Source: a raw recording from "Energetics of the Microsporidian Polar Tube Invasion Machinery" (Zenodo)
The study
Live spores of the microsporidian Anncaliia algerae are filmed in a polar tube firing (germination) assay. The polar tube is the parasite's invasion apparatus. Methylcellulose, a thickener, raises the viscosity of the medium; conditions are 0% (control), 0.5, 1, 2, 3 and 4%.

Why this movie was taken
It is one of many clips collected to compare firing across viscosities; this is spore 5 of the 3% condition and was not selected for what it shows. There is one greyscale channel of high-speed transmitted light (exact contrast method uncertain) and no fluorescent marker: brightness reflects refraction and focus. The single panel is 58.2 by 23.6 µm (0.1524 µm per pixel), with no printed clock or labels. It has 201 frames, 7.59 ms apart (about 132 per second), from 0 to 1.52 s. Time 0 is only the clip start; the germination trigger, its timing and the temperature are unknown. The authors cropped the clip in space and time around one spore, which is not marked; other spores and their tubes may be in view. All frames are kept, with light smoothing and a fixed nonlinear contrast curve that boosts faint detail near background grey. Anything out of focus or outside the crop may be missed.

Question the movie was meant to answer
In medium with 3% methylcellulose, does a spore fire its polar tube during the clip, and if so when, along what path, how far and how fast?

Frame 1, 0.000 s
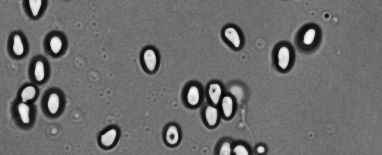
These are dormant *Anncaliia algerae* spores, each a walled cell about 4 µm long packed for a single injection. From other work, a chitin and protein coat encloses the infectious sporoplasm with its nuclei, a posterior vacuole, and a polar tube coiled around the contents and anchored at the apical end. On germination, pressure is thought to build, probably osmotically, until the tube bursts through the thin apex, everts as it lengthens and carries the sporoplasm out through its narrow bore, normally within a second or two. Thickening the medium with 3% methylcellulose tests how this machinery copes with extra external drag, and whether the main energy cost lies outside the tube or inside it.

Most spores here are still loaded: their intact, dense contents refract strongly, giving bright interiors within dark borders. Small dark spots in a few may be vacuoles or other inclusions, though focus could also produce them. A thin, knobbed filament lies beside the central cluster of four and is probably a tube fired earlier. Its owner is uncertain. The pale body next to it could be a spent spore, but fired spores of this study keep a bright rim around a dark centre, whereas this body has only a soft, wide border, so it may simply be a spore out of focus. No other spore shows a clear tube, and one frame cannot show whether that filament is still extending.

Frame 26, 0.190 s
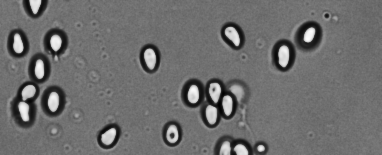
The upper-left spore, next to the one at the far left, has begun to germinate: its wall appears to have opened at the tapered end, which marks that end as apical. The rim there is closed at 0.091 s, notched by 0.129 s, and has a short, bright bud by 0.160 s. By 0.190 s the bud reaches only about 1 µm past the rim, having grown little over the last 30 ms. The bud is probably the anchoring disc and the first everting stretch of polar tube pushing through the thin apex.

This start is slow beside the 100 µm/s or more reported for full firing in other work. The apex may still be yielding, or the thickened medium may be resisting. The spore stays large and refractile, so most of its contents must still be inside.

The filament by the central cluster has not lengthened, supporting an earlier, finished discharge. The other spores remain intact.

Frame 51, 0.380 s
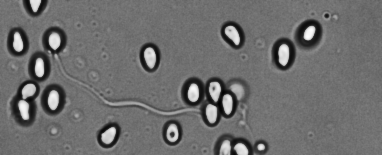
The germinating spore is now firing fully. Its polar tube grew from about 1 µm to roughly 26 µm, averaging about 130 µm/s, despite the 3% methylcellulose. Visible tip speed rose from about 90 µm/s just after 0.190 s to 150–180 µm/s near 0.35 s, so the slow start was probably the apex yielding rather than a limit set by the medium.

The tube already laid down keeps its bends while new length appears only at the tip. This fits eversion: tube material probably runs forward inside the stationary outer wall and turns inside out at the front. Sliding drag along the deployed tube should therefore be small, whereas flow and friction inside it may cost more.

The tip has curved across to the central cluster and meets the outline of its lower spore, where it may be passing over or under, or touching. The firing spore shifts back about 0.15 µm relative to its drifting neighbours as the tube takes off. It then stops drifting at about 0.27 s while they continue, as if firing had pushed it back and its tube now held it. Its interior is still bright but has begun to dim and broaden since about 0.3 s, probably because tube and contents are leaving. The other spores stay intact.

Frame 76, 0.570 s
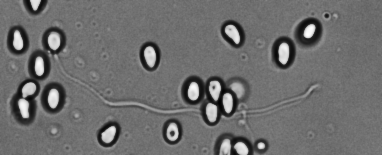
The polar tube is still everting, but it has passed its fastest phase. The tip emerged beyond the central cluster and reached roughly 45 µm from the spore, crossing the older filament in projection. Because it reappears almost in line with its approach, it probably passed over or under the cluster's lower spore rather than being blocked or piercing it.

Tip speed peaked near 170–195 µm/s while crossing the cluster and up to 0.441 s, then fell in two steps: to about 95 µm/s until roughly 0.49 s, and to about 35–40 µm/s since. The medium is the same throughout, so external viscosity alone does not explain the change. Falling spore pressure and longer internal flow through the narrow tube are likely causes. Growth out of the focal plane would also look slower, and could contribute to the second step because the tip brightens and kinks soon after it begins.

The newest segment is kinked while the older tube largely holds its path, again supporting growth at the tip. The firing spore is losing refractivity: its bright interior has broadened and dimmed, and a grey patch has appeared in it since about 0.5 s. Its contents are therefore probably thinning out or moving into the tube, though no sporoplasm is seen emerging.

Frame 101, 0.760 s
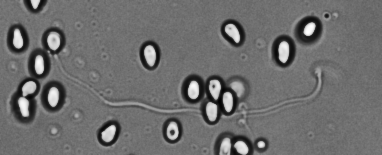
The polar tube is probably still everting, but its leading end is leaving the focal plane, so its true length can no longer be followed. From 0.600 s a blurred extension leads the sharp tube, and it swings round from pointing ahead to curving back. By 0.760 s it is a faint arc beyond a bright, hooked end. That end is probably where the tube turns up or down through the focal plane, rather than its true tip or emerging sporoplasm. The in-focus part gained only about 3 µm. Counting the arc adds roughly 4 µm, giving an approximate minimum of 35 µm/s.

The last few micrometres already laid down also swung sideways, from a kink into a smooth upward bend, while the tube nearer the spore kept its path. Tip growth therefore still fits, but the young distal tube is flexible and is probably being bent by forces at its advancing end. The grey patch inside the firing spore is darkening steadily, so its contents are probably becoming less dense. The bright rim that remains does not show the spore is still loaded: a spore in plain medium from the same study keeps such a rim around a dark centre after firing.

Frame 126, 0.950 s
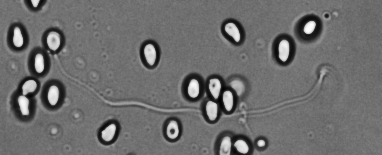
The polar tube no longer gains measurable length in the focal plane. Instead, its distal end is being reoriented, so either eversion has nearly stopped or it is continuing out of focus. The hooked end shifts sideways by less than 1 µm, and the last few micrometres of tube lean over, opening their tight bend. At under 10 µm/s, this is far slower than the earlier tip growth. The blurred arc beyond the hook grows fainter and curves farther round, which fits a distal section curling deeper out of focus, perhaps while still extending. In a plain-medium spore of the same study, the distal tube likewise curled into a loop once it was out.

Continued eversion could push back on the young tube and bend it. Elastic relaxation after growth stops would look much the same. The tube nearer the spore keeps its path, so only the distal part is being moved.

The firing spore keeps its bright rim, but its grey patch has become darker and larger, which fits continued loss of dense contents. No sporoplasm is visible at the tube. From other work, elongation is followed by a static phase before cargo emerges at the far end (PMC10381864), so its absence now does not mean delivery has failed.

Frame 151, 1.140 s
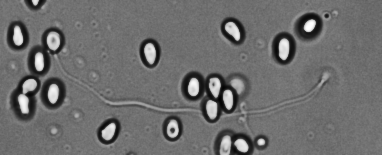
Fast polar tube extension is over in the plane we can see, and the distal tube is still slowly changing shape. Its in-focus end shifts by about 1 µm, or roughly 5 µm/s, mostly before 1.05 s. The last few micrometres keep leaning over, so the former tight bend becomes a shallower curve. The blurred section beyond the end loses its clear outline, while a dim shadow appears on the side facing the spores. The hidden section has therefore probably kept curling round in the same sense and tilted farther out of focus. Hidden eversion cannot be excluded.

The decelerating creep slightly favours elastic unbending of a flexible tube against viscous drag over continued pushing from a growing tip, though weak residual eversion could look similar. The older tube keeps its course.

The firing spore's grey patch grows darker and longer behind its bright rim, so its interior is still losing density, but more slowly. No sporoplasm appears along or beyond the visible tube, so cargo in transit, arrested cargo and delivery out of focus all remain possible. The neighbouring spores have not fired.

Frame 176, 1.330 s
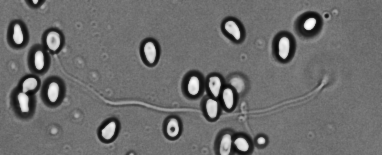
The polar tube has nearly settled in the plane we can see, while its hidden end may still be moving. The in-focus tube near its end shifts by only about 0.5 µm, or 2–3 µm/s, continuing the same sideways lean at roughly half the previous rate. This slowing creep again fits a flexible tube relaxing against viscous medium, though weak pushing from an out-of-focus tip is not ruled out.

Around that end, the haze becomes broader, and the dim shadow facing the spores strengthens and spreads farther round. A hidden distal loop has probably tilted or moved farther from focus. It could also be lengthening there, or releasing sporoplasm out of view, but the blur cannot distinguish these. The change is gradual, whereas cargo in a plain-medium spore of the same study appeared at the tip within tens of milliseconds, so release here is not the favoured reading.

The older tube keeps its course, and the firing spore's grey patch spreads only slightly, so its loss of refractivity has nearly levelled off. Without visible cargo in the tube, neither completed nor stalled delivery can be established. The neighbouring spores remain unfired.

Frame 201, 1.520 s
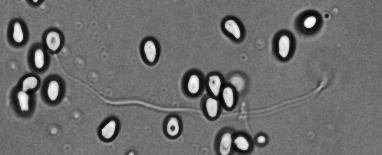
The visible polar tube has essentially come to rest: the in-focus tube near its end shifts by only about 0.1–0.2 µm, too little to separate continued relaxation from slight drift. The tube keeps its course. Only the haze beyond its end changes, growing fainter and spreading into a dim, broad arc on the side facing the spores. That probably marks a hidden distal loop moving farther from focus, though late eversion or released sporoplasm could contribute.

For this 3% spore, then, the tube emerges by about 0.14 s, peaks near 170–195 µm/s by 0.441 s and largely leaves view after 0.6 s. The visible tube measures roughly 46–48 µm along its curved path, at least about 50 µm with the early arc. Thickened medium therefore did not prevent fast, long firing, but a single spore cannot show how much it slowed it.

The spore now has a dark, elongated centre inside a bright rim, the look of fired spores elsewhere in this study. It has probably lost dense contents, but in a plain-medium spore this look came about a second before cargo emerged. No rounded cargo body appears here, so infectious delivery remains undemonstrated and may still be in transit. No neighbour fired.

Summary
A dormant *Anncaliia algerae* spore is a loaded injector. From other work, pressure probably drives its coiled polar tube out through the thin apex, turning it inside out so that the infectious sporoplasm can pass through it. Here the upper-left spore opened at its apex by about 0.13 s, showed a short bud by about 0.14 s, and crept to near 1 µm by 0.19 s. It then fired a tube of about 26 µm by 0.38 s, peaking near 170–195 µm/s up to 0.441 s. Growth fell to about 95 µm/s until 0.49 s and then to about 35–40 µm/s by 0.57 s. New length appeared at the tip while older tube kept its bends, which supports eversion. After 0.60 s the leading part blurred and curled out of focus. The distal tube then leaned over at a decaying rate, probably through elastic relaxation or weak residual pushing, and was nearly still by 1.52 s. From about 0.3 s the spore's interior dimmed and broadened, and from about 0.5 s a grey centre darkened inside a bright rim, levelling off after about 1.15 s. It has probably lost dense contents, but no sporoplasm was seen emerging. An older filament, probably an earlier tube, was already present, and no neighbour fired.

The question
The movie answers this partly. Firing itself is clear: the spore is closed at 0.091 s, and a bud is visible by about 0.14 s. By 0.380 s the tube curves to the central cluster. By 0.570 s it has passed over or under the lower spore there and crossed the older filament, and by 0.760 s it bends toward the right-hand spores. The visible path measures 46–48 µm, or at least about 50 µm with the blurred arc. Speed averaged about 130 µm/s from 0.190 to 0.380 s. Final length, stopping time and late speed are unknown because the tip left focus after 0.600 s. The effect of 3% methylcellulose needs comparison with other conditions.

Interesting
1. Firing may push the spore back and then anchor it. Intact spores drift 1.2–2.2 µm relative to fixed specks. The firing spore drifts with its neighbours at first, shifts back an extra 0.15 µm as the tube takes off, then stops drifting at about 0.27 s. Its tube also stays within about 0.25 µm wherever it could be followed before the flexible end. The tube may stick to the glass. The halt is clear, but the small recoil and the cause of the halt are uncertain. Gentle flow over coated and uncoated glass would test this. The cluster's lower spore also drifts without dragging the tube, which argues against piercing.

2. Growth slows in two steps, at about 0.44 and 0.49 s, in unchanged medium. Falling pressure or rising internal friction could explain this, but so could growth out of plane, especially for the second step. My confidence is moderate. Fast three-dimensional imaging, with osmotic changes to the spore, could separate these.

3. The spore's dark centre and bright rim resemble fired spores elsewhere in this study, so the surviving rim is poor evidence that contents remain. From other work, a static phase separates elongation from cargo emergence (PMC10381864). In a plain-medium spore of this study, a dense body appeared abruptly at the tip more than a second after the tube was out. This clip may end during that wait, or the release may be out of focus. My confidence is moderate for loss of contents and low for delivery. Labelled nuclei and sporoplasm membrane, followed for several seconds, would show whether cargo exits.

